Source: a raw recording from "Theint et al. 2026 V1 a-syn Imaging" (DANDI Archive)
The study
Lewy body dementias involve alpha-synuclein aggregates in cortical neurons and impaired visual perception. Thy1-jRGECO1a mice were injected in primary visual cortex (V1) with alpha-synuclein pre-formed fibrils, which seed aggregates, or a control solution, then imaged awake through a cranial window over the following months.

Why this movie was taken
It is one of many recordings collected to compare spontaneous and visually evoked activity. This one is spontaneous: awake, head-fixed, black screen, 1 month after injection, upper layers of V1. The file does not say which injection this mouse received. Two-photon imaging shows jRGECO1a, a calcium indicator that brightens when neurons and their processes fire; it does not report aggregates. Left: fluorescence. Right: rise above each pixel's 30th percentile in this clip, 0% black to +79% white; faint flickering grain is photon noise. The clip is a 59.6 s excerpt (raw frames 840-1439 of 3000), four raw frames averaged per frame (about 0.4 s each), smoothed and rigidly aligned; motion in depth remains and bleaching is uncorrected. Pixels are 1.1 µm. Contrast is specific to this movie; orientation may be rotated or mirrored. It was not chosen for its content and may be uneventful.

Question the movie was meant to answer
Which cells or processes in this field, if any, change in brightness without a visual stimulus, and when, where and how strongly?

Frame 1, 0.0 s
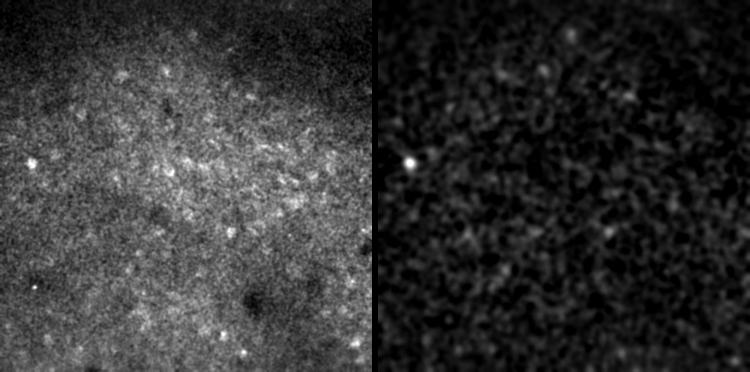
Excitatory neurons in the upper layers of V1 are being watched in an awake mouse with no visual stimulus. Thy1-driven jRGECO1a fills mainly pyramidal cells and their processes. When a neuron fires, calcium enters through voltage-gated channels and the indicator brightens within a fraction of a second. In layer 2/3 of V1 in other Thy1-jRGECO1a mice, under anaesthesia, the signal then halves in about 0.11-0.18 s [PMC6181368], so a brief burst may fill only one of these 0.4 s frames, and a signal lasting several frames suggests continued spiking. Even in darkness, recurrent cortical input, thalamic drive and arousal normally keep such cells sporadically active. The experiment asks whether seeded alpha-synuclein changes that activity, but this mouse's injection is unknown and aggregates are not visible here.

At the start the network is mostly quiet. Intermingled dendrites and axons form a diffuse neuropil glow dotted with brighter compact profiles, while the rounded dark gaps are probably blood vessels or their shadows. One compact profile near the left edge, roughly 10 µm across and so probably a small soma, stands far above its own baseline, already in a calcium transient. A few other spots are faintly raised, barely above photon noise. Many of the bright profiles show little rise, so their brightness reflects resting indicator level, perhaps including jRGECO1a trapped in lysosomes [PMC4846379], rather than current firing.

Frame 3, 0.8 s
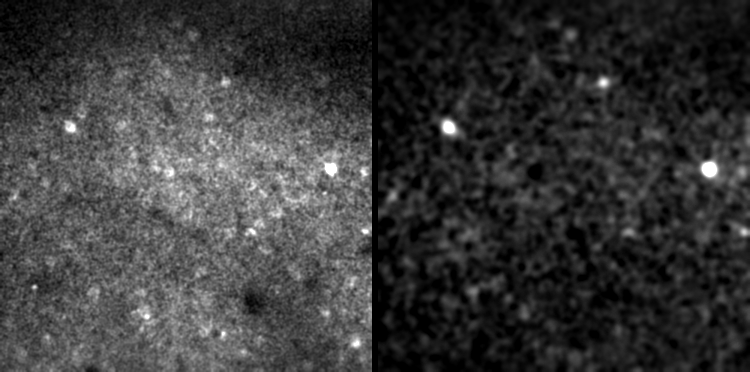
Two separate cells now rise far above their own baselines, one in the upper left and one near the right edge, each reaching about the top of the +79% scale. The left one was already clearly raised at 0.4 s, at roughly half its later rise, while the right one appears only at 0.8 s. A weaker profile near the upper margin builds over both steps. Sparse, staggered firing is more likely than one synchronous population event, and profiles about 12 µm wide are probably somata, since a dendrite in cross-section would be narrower.

The profile active at the start has lost about two-thirds of its rise by 0.4 s and is near baseline by 0.8 s, which fits the fast clearance reported for this mouse line. The texture of the surrounding tissue does not shift detectably, so the abrupt right-hand rise is what a spike burst between two 0.4 s frames should look like, although a small local change of focus cannot be excluded. The whole field is slightly brighter at this moment.

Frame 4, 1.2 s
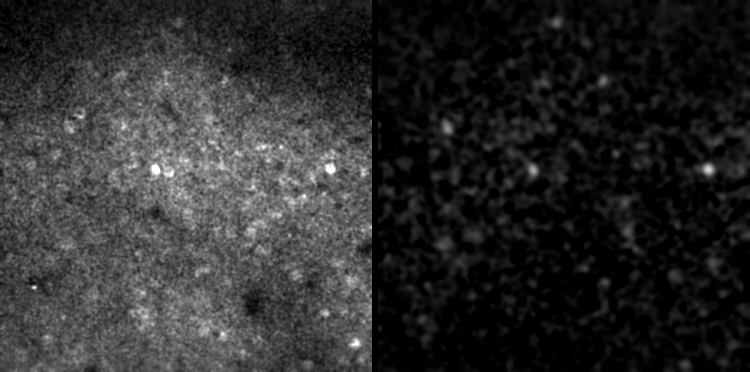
The first transients fade as another cell begins to fire. The right-hand profile falls from the top of the scale but stays well above baseline, probably because calcium is still entering or being cleared. The upper-left profile drops further, to a faint ring beside a second ring. Rings fit small somata with indicator kept out of the nucleus, as expected for jRGECO1a, whose nuclear export signal confines it to the cytoplasm [PMC4846379].

Left of centre, one of two adjoining profiles brightens sharply within one frame. It was dimmer than its usual level at 0.8 s, while its partner about 15 µm away does not rise with it. Since the tissue texture shows no field-wide change, firing in this one cell is more likely than a focus change alone, though its outline also fills in and some local movement is possible. The whole field dims by several percent, dark areas included, so the slight dimming of other profiles says little about their firing. No population-wide activation is visible.

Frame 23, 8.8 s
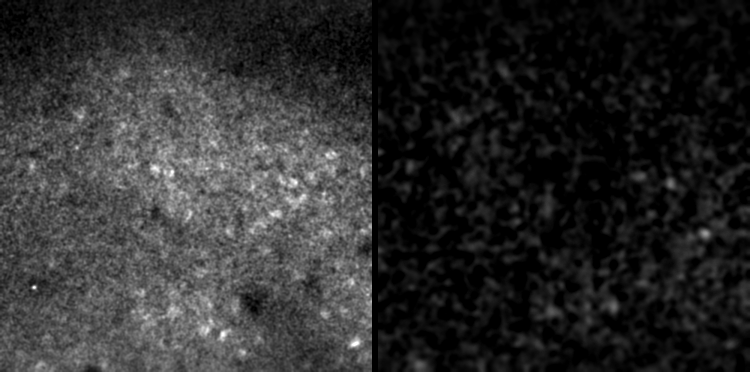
Single pyramidal-cell profiles keep firing in turn while the surrounding neuropil stays near baseline, so this remains sparse activity rather than a population burst. The left-of-centre cell that rose at 1.2 s stays bright at 1.6 s and fades by 2.4 s. The lower of the two upper-left rings, the profile that rose at 0.8 s, is at baseline at 2.4 s, climbs from 2.8 s past the +79% scale at 3.6 s and fades through 4.8 s. Lasting about 2 s, this needs repeated spiking. Its upper neighbour is quiet then and has its own moderate rises at 2.0 and 6.0 s, so the two somata fire independently.

A profile just below centre passes the top of the scale at 6.0 s, is still strong at 6.4 s and has subsided by 7.2 s, another secure transient. A cell right of centre follows at 6.8-7.2 s. In the lower left, one profile builds from 4.0 to a peak at 4.8 s and another flares at 2.4 s and again at 7.6-8.0 s, rises that are probably spiking. The tissue texture stays the same throughout, so repeated jumps between focal planes are not evident. By 8.8 s the field is quiet, with only weak rises on the right.

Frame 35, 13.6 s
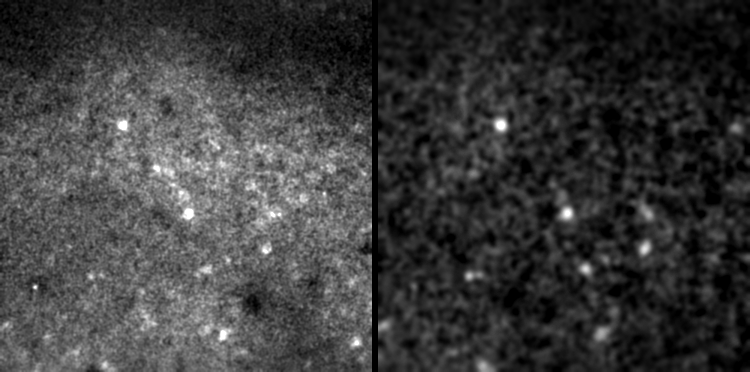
Pyramidal-cell profiles keep firing in small, changing groups. At 9.2 s a lower-field profile left of centre and one right of centre flare strongly and fade by 10.0 s. At 9.6 s a different set is bright, one profile on the left and two toward the right edge. These rises are mostly gone by 10.4 s, as brief bursts should be with this fast indicator.

A profile near the upper margin flares at 11.6 s. The profile just below centre, active at 6.0 s, rises again at 11.6-12.0 s, returns to rest from 12.4 to 13.2 s and fires once more at 13.6 s. Its return to its usual resting level for more than a second, with no change in the surrounding tissue, makes two separate bursts likelier than one transient interrupted by movement.

By 13.6 s it and an upper-left profile, which began rising at 13.2 s, stand near the top of the scale, and several weaker profiles rise in the lower half, so a loose cluster of firing is starting. The whole field brightens by about 8% at the same moment, and the tissue texture changes slightly, so a little movement may accompany it.

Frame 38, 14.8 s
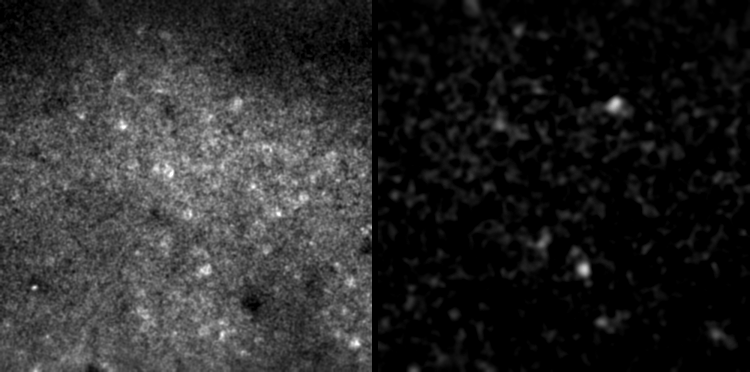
Many pyramidal-cell profiles fire within about a second of one another, the clearest cluster so far: about nine stand more than 40% above their own resting contrast at 14.0 s, and seven at 14.4 s. The near-centre profile is strong at 13.6 and 14.0 s. A weaker profile just below centre climbs past the top of the scale at 14.0 s, and one right of centre in the upper field does so at 14.4 s. Both are still raised at 14.8 s, longer than a single brief burst should last with this indicator, so these cells probably keep spiking. The upper-left profile dips at 14.0 s, recovers at 14.4 s and is still above its surroundings at 14.8 s, which suggests repeated bursts. The active set differs from frame to frame, so the cells are only loosely coordinated.

The field as a whole is 8-10% brighter until 14.4 s, then drops by about 13% within one frame. The vessel shadow and dim upper margin drop with it, so the signal cannot be assigned to local neuropil. It may be light from many active out-of-focus processes as shared input ends, or an imaging change. The fast indicator could follow so quick a fall. A small change in tissue texture leaves some role for movement.

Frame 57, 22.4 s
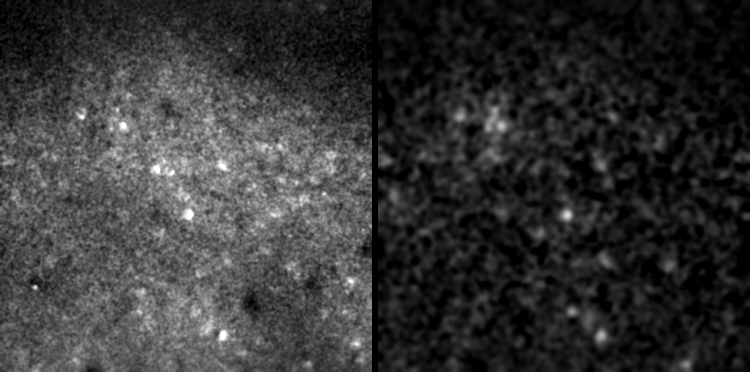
Individual pyramidal cells keep taking turns, with no population burst. The profiles still fading at 14.8 s are down by 16.0 s, when a new one just right of and below centre brightens. Around 16.8-18.4 s a spot below and right of centre stays raised for over a second. At 17.2 s fainter spots form an oblique row with it, which could be one dendrite crossing the plane or cells lying in line. The near-centre profile fires again at 17.6 s as a lower-left one flares at the margin. The compact upper-left profile reaches the top of the scale at 18.4 s and is at baseline by 19.2 s.

The left member of the left-of-centre pair brightens weakly at 17.2 s and more strongly at 20.0-20.4 s, while its partner hardly changes. With the tissue texture steady, spiking is the better reading, particularly at 20.4 s. A lower-margin profile is raised at the same time. At 21.2 s another peaks below centre, beside the one active at 14.0 s, and fades by 22.4 s.

By 22.4 s the near-centre profile and an upper-left group rise moderately as the whole field brightens by about 5%.

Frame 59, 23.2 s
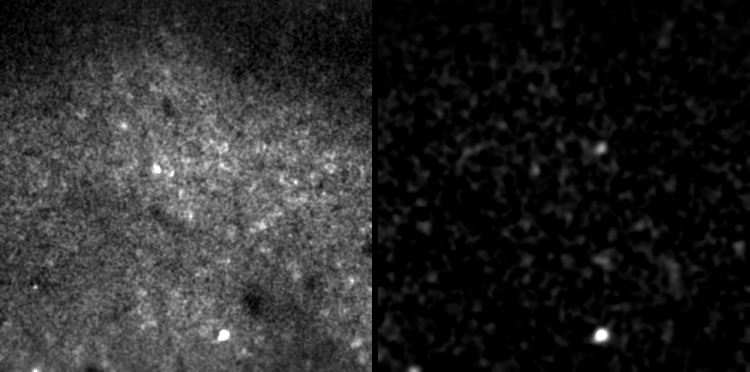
One pyramidal cell, probably a small soma, fires a sustained burst while the rest of the field quiets. The profile near the lower margin, only moderately raised at 22.4 s, climbs at 22.8 s and reaches the top of the scale at 23.2 s. Its rise over successive frames as the surrounding signal falls favours calcium building up over repeated spikes.

The upper-left group loses most of its rise within 0.4 s, and the near-centre profile holds at 22.8 s before fading by 23.2 s. Both are compatible with calcium clearance in this fast indicator once spiking stops. The field-wide lift ends at the same time, and the tissue texture does not change detectably, so there is no sign that the cells simply left focus. The lift had reached beyond the upper-left group, so it was not evidence of local input there.

At 23.2 s, an upper profile right of centre and another cut off by the lower-left margin are moderately raised. Both are tentative, each being seen in only one frame of this interval. Activity remains sparse.

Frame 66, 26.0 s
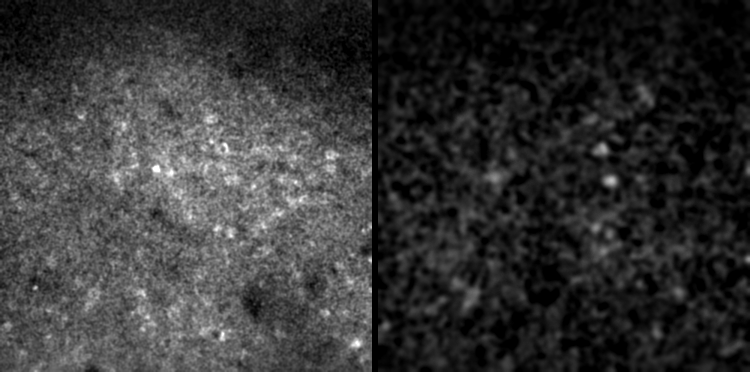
A second loose group of pyramidal cells fires about a second after the lower-margin burst, and one upper-field cell then becomes active again. The lower-margin profile fades over two frames, to near baseline by 24.0 s, as calcium clears.

At 24.0-24.4 s six to eight profiles are raised together: one at the left margin, one at the lower-right corner, the left member of the left-of-centre pair, and weaker ones elsewhere. The profile below centre that fired at 14.0 s also rises at 23.6 s, peaks at 24.0 s and decays through 25.2 s. This graded course, with no change in the surrounding tissue, is probably slow or repeated spiking rather than a shift of focus. The group is scattered across the field, so shared input to distant cells is possible but not shown.

The upper profile right of centre, raised at 23.2 s, is quiet by 24.0 s, rises at 25.2 s, peaks at 25.6 s and stays raised at 26.0 s, when it resolves as a ring. This favours a small soma firing intermittently. Just below it, another profile rises at 26.0 s as the whole field brightens by about 5%.

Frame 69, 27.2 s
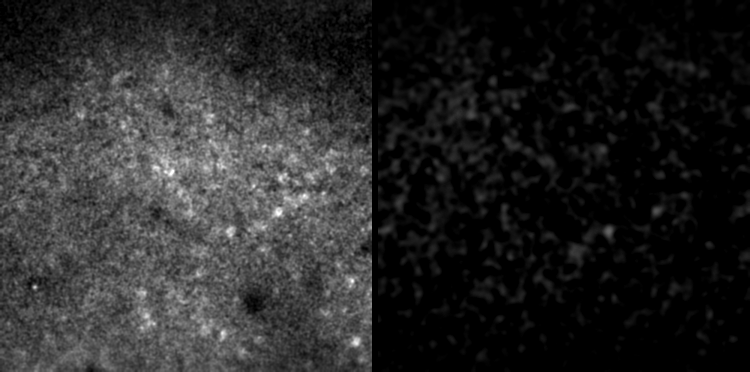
The pyramidal cells fall nearly silent over this interval. The upper ring right of centre loses almost all its rise by 26.4 s and the profile just below it loses most of its own, as the small field-wide lift also ends. Loss within one 0.4 s frame is expected for this indicator once spiking stops, and the tissue texture is unchanged, so the ring's rise from 25.2 to 26.0 s was probably firing.

The only later candidates are brief. A spot near the lower-right margin rises at 26.4 s, is weaker at 26.8 s and gone by 27.2 s, a graded decline that fits a short burst in a soma or cut dendrite. A profile in the lower field left of centre rises weakly at 26.8 s alone and remains uncertain.

By 27.2 s only faint spots remain around the centre, and the left member of the left-of-centre pair is at its resting low. The lull shows that the active cells do not fire continuously, but pause together at times.

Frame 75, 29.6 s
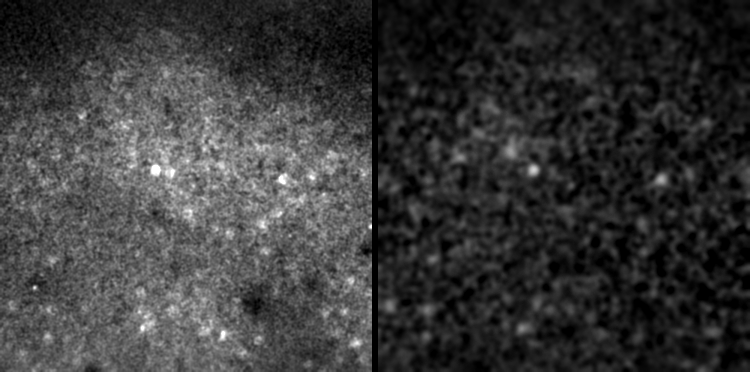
Pyramidal cells resume firing in a staggered sequence, ending the lull, and the whole field then brightens weakly. A profile near the upper margin rises strongly at 28.0 s, holds at 28.4 s and is near baseline by 28.8 s, while the near-centre profile rises moderately at 28.4 s. Two neighbours on the right then overlap. The one nearer the edge is strong at 28.4 and 28.8 s and fading at 29.2 s, while the other climbs from a faint rise at 28.4 s past the top of the scale at 29.2 s, then falls to a moderate rise by 29.6 s. Its graded build-up over about a second is one of the clearest transients so far, probably calcium from repeated spikes in one cell.

At 29.6 s the left member of the left-of-centre pair brightens while its partner hardly rises, which favours firing. Part of its rise is the 7% brightening of the whole field, which reaches the vessel shadow and the dim margins as well as neuropil. That lift could be light from many active processes under shared input or arousal, but an imaging change would look similar.

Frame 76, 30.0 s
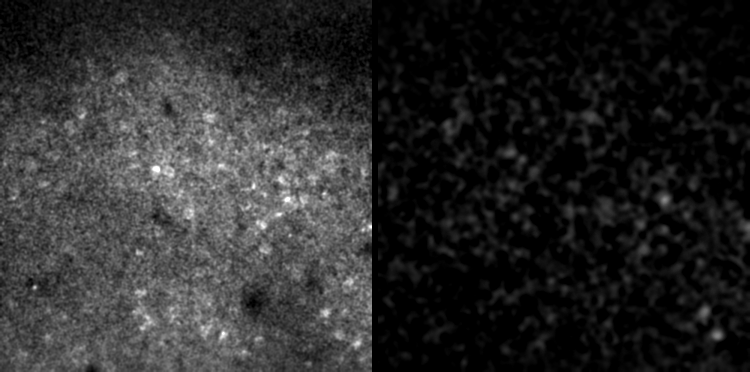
The pyramidal cells fall back toward quiet, and the weak field-wide lift ends within 0.4 s. The vessel shadow and dim margin fall by about as much as the neuropil, so the change is not confined to active processes in this plane. Shared input or arousal could have subsided, with scattered light from many processes falling together, but the movie cannot separate that from an imaging change. The tissue texture stays the same, so a focal shift is not evident.

The left member of the left-of-centre pair loses nearly all its rise in this one step. That is compatible with fast calcium clearance in these mice, so a short burst at 29.6 s remains the likelier reading. The strong right-hand profile is now near baseline. Its decline from 29.2 s took longer than a single clearance, which suggests its spiking tapered off.

Moderate rises appear just below that profile, at the right edge and in two profiles near the lower-right margin. These may be a few neurons starting to fire, but one frame cannot establish it.

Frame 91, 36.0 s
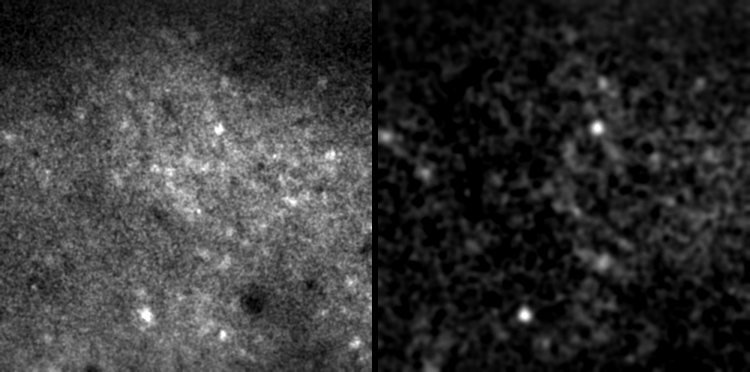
Pyramidal cells fire sporadically after 30 s, then build into a loose, staggered cluster. One of the lower-right profiles seen at 30.0 s strengthens at 30.4 s and is gone by 31.2 s, and the compact upper-left profile flares at 30.8 s, so both were brief firing. After a quiet spell, a lower-left profile rises at 33.2 s and decays over about 0.8 s, with the compact upper-left profile active at the same time.

The upper of the two upper-left rings stays raised from 34.0 to 35.2 s with a partner near the right edge at 33.6-34.0 s. At 35.2 s about eleven profiles are raised together, including a lower-margin one that builds at 34.8 s, peaks at 35.2 s and has mostly fallen by 35.6 s. One below and right of centre is strong at 35.2 s, gone at 35.6 s and only weakly back at 36.0 s, so it does not show one smooth decay.

By 36.0 s the active set has changed. The lower-left profile is strong again, probably from spiking, and one in the upper field right of centre flares. Here the tissue texture really does change and the bright speck dims, so movement contributes to this turnover and some of the changes since about 34.4 s are less secure.

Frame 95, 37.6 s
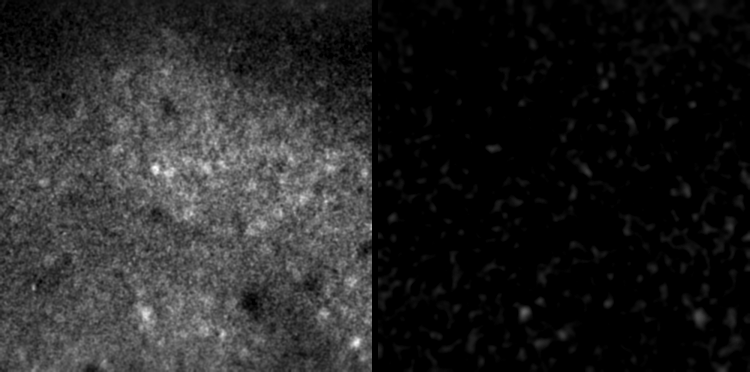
One pyramidal cell in the lower left fires a sustained burst as the brain moves. Its profile stays raised from 36.0 to 37.2 s, reaching the top of the scale at 36.0, 36.8 and 37.2 s, and this survives the changes in the surrounding texture, which strengthens the case for repeated spiking. Its dip at 36.4 s is movement, since it and an upper-field profile are smeared in the same direction and the tissue loses its sharpness across the field. This is the clearest physical displacement so far.

The upper-field flare of 36.0 s is displaced and smeared at 36.4 s, then gone by 36.8 s, so its firing is insecure. At 36.8 s a right-edge profile brightens strongly for one frame. A lower-right neighbour stays moderately raised at 37.2 s and resembles a small soma's ring.

By 37.6 s the whole field is about 7% dimmer than usual, the dim margin included. This masks activity: the lower-left cell looks only faintly raised but is still well above its surroundings. The apparent silence is therefore partly a drop in overall signal at the end of the movement, and need not mean that all firing stopped.

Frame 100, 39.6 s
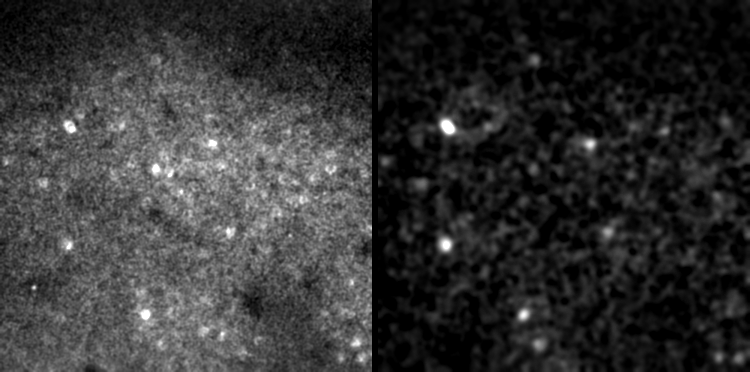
Several pyramidal cells fire in a loose, staggered cluster once the tissue has settled. The whole field is at its dimmest at 38.4 s and returns to its usual level at 38.8 s, so the silence just before is exaggerated. The lower-left cell leads. It had stayed above its surroundings since the burst around 36-37 s, reaches the top of the scale at 38.8 s and declines over the next 0.8 s. That is longer than this indicator takes to clear, so its spiking probably tapers off gradually.

The lower of the two upper-left rings, which fired at 0.8 and 3.6 s, also rises at 38.8 s, dips slightly at 39.2 s and is at the top of the scale by 39.6 s, a renewed and prolonged burst. A profile just above centre builds over three frames, favouring accumulating calcium. Another on the left, above the lower-left cell, appears abruptly at 39.6 s and remains tentative.

The general brightening from 38.8 s is mostly recovery from the preceding dip. With the tissue texture back to normal, the cells' own rises stand out as local signals.

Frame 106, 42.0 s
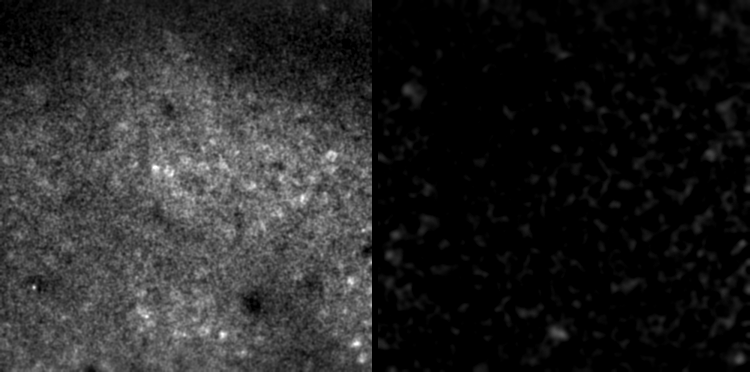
Several pyramidal cells fire in a staggered sequence, and the field then falls nearly silent. The left member of the left-of-centre pair flares to the top of the scale at 40.4 s, then fades step by step to a faint rise at 41.6 s and baseline at 42.0 s, while its partner hardly changes. Decay over more than a second is several times slower than this indicator's clearance, so this cell probably keeps spiking at a falling rate.

The lower upper-left ring stays strong until 40.8 s, a burst of about 2 s. So does the left profile that appeared at 39.6 s, which dips at 40.0 s and recovers, making repeated spiking there likely. Both are near baseline at 41.2 s, a fall within one frame that fits calcium clearance once spiking stops. A right-edge profile, active at 0.8 and 34.0 s, joins at 40.8 s. The lower-left burster peaks again at 41.2 s and is weaker at 41.6 s, another burst.

By 42.0 s the whole field has dropped by about 7%, the vessel shadow included, without a detectable change in tissue texture. Reduced shared input is possible, but so is a change in overall signal.

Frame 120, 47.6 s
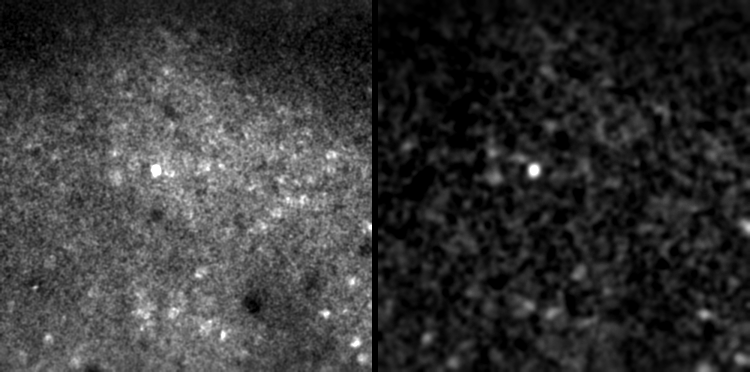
After a brief lull, pyramidal cells resume firing in turn, and the left member of the left-of-centre pair becomes the most clearly active. It is raised at 44.0 s, reaches the top of the scale at 44.4 s, declines through 44.8 and 45.2 s to near baseline by 45.6 s, then climbs from a faint rise at 46.8 s past the top of the scale at 47.6 s. Its partner hardly changes, so two separate spike bursts in one cell are more likely than focus.

Two neighbouring cells near the left margin also flare. The one active at the start of the recording rises abruptly at 42.4 s, holds at 42.8 s and is mostly gone by 43.2 s. The other, about 25 µm away, does so at 44.0 s, with some rise left at 44.4 s. They are different neurons firing in succession. An upper-right profile flares at 42.8 s and another on the right at 44.8 s, both probably brief.

By 47.6 s, a right-edge profile and several lower ones join as the whole field brightens by about 5%, perhaps from shared input or arousal. One lower-right profile was also bright at 43.6-44.0 s, so it probably fires repeatedly.

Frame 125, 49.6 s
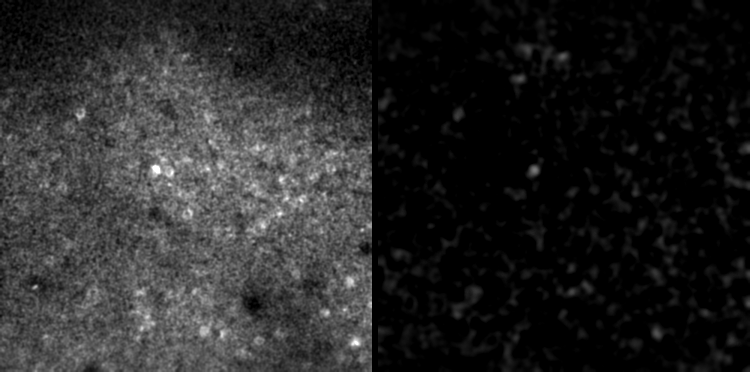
Pyramidal cells on the right fire one after another, and the field then falls almost silent. A profile near the right edge rises abruptly at 48.0 s, reaches the top of the scale at 48.4 s and has largely faded by 48.8 s. A dimmer form stays visible there afterward, and the speed suits this fast indicator, so a brief spike burst is the likely cause. It is the cell that fired at 0.8 and 40.8 s. As it drops, a neighbour to its lower left peaks at 48.8 s, with weaker rises in the frames on either side, a different cell firing briefly.

The left member of the left-of-centre pair falls at 48.0 s, stays moderately raised at 48.4-48.8 s, is near baseline at 49.2 s and faintly raised at 49.6 s. Weak repeated spiking could produce this. The profile below and right of the pair also rises modestly at 48.4-49.2 s.

By 49.6 s the whole field is about 5% dimmer than usual, which exaggerates the quiet. The tissue texture does not change, so the lull may be a real pause in firing combined with a lower overall signal.

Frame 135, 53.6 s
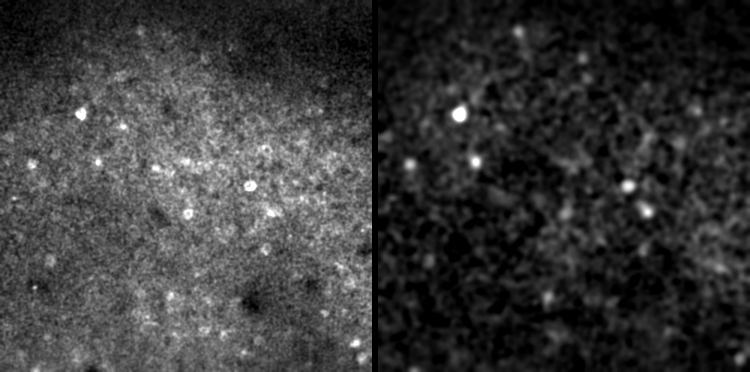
Pyramidal cells stay mostly quiet for about 3 s, with only brief rises on the right at 50.4 s and at the lower edge at 52.8 s, then several become bright together within 0.8 s, a loose cluster of firing. The upper of the two upper-left rings is the most secure: it was a resting ring at 49.6 s, but by 53.6 s it is filled and past the top of the scale, more than sharper focus alone would readily give. A left neighbour, a ring right of centre and a profile just below that ring also rise strongly, and the left-margin cell joins. The ring shape suggests a small soma with indicator kept out of its nucleus.

The left member of the left-of-centre pair, weakly raised until 52.8 s, declines over the next two frames as the others brighten, so this cell falls silent when the cluster starts. The tissue texture does not jump here, so the cluster is probably firing rather than a new focal plane. The whole field brightens by about 7%, most clearly on the right, perhaps from shared input or arousal.

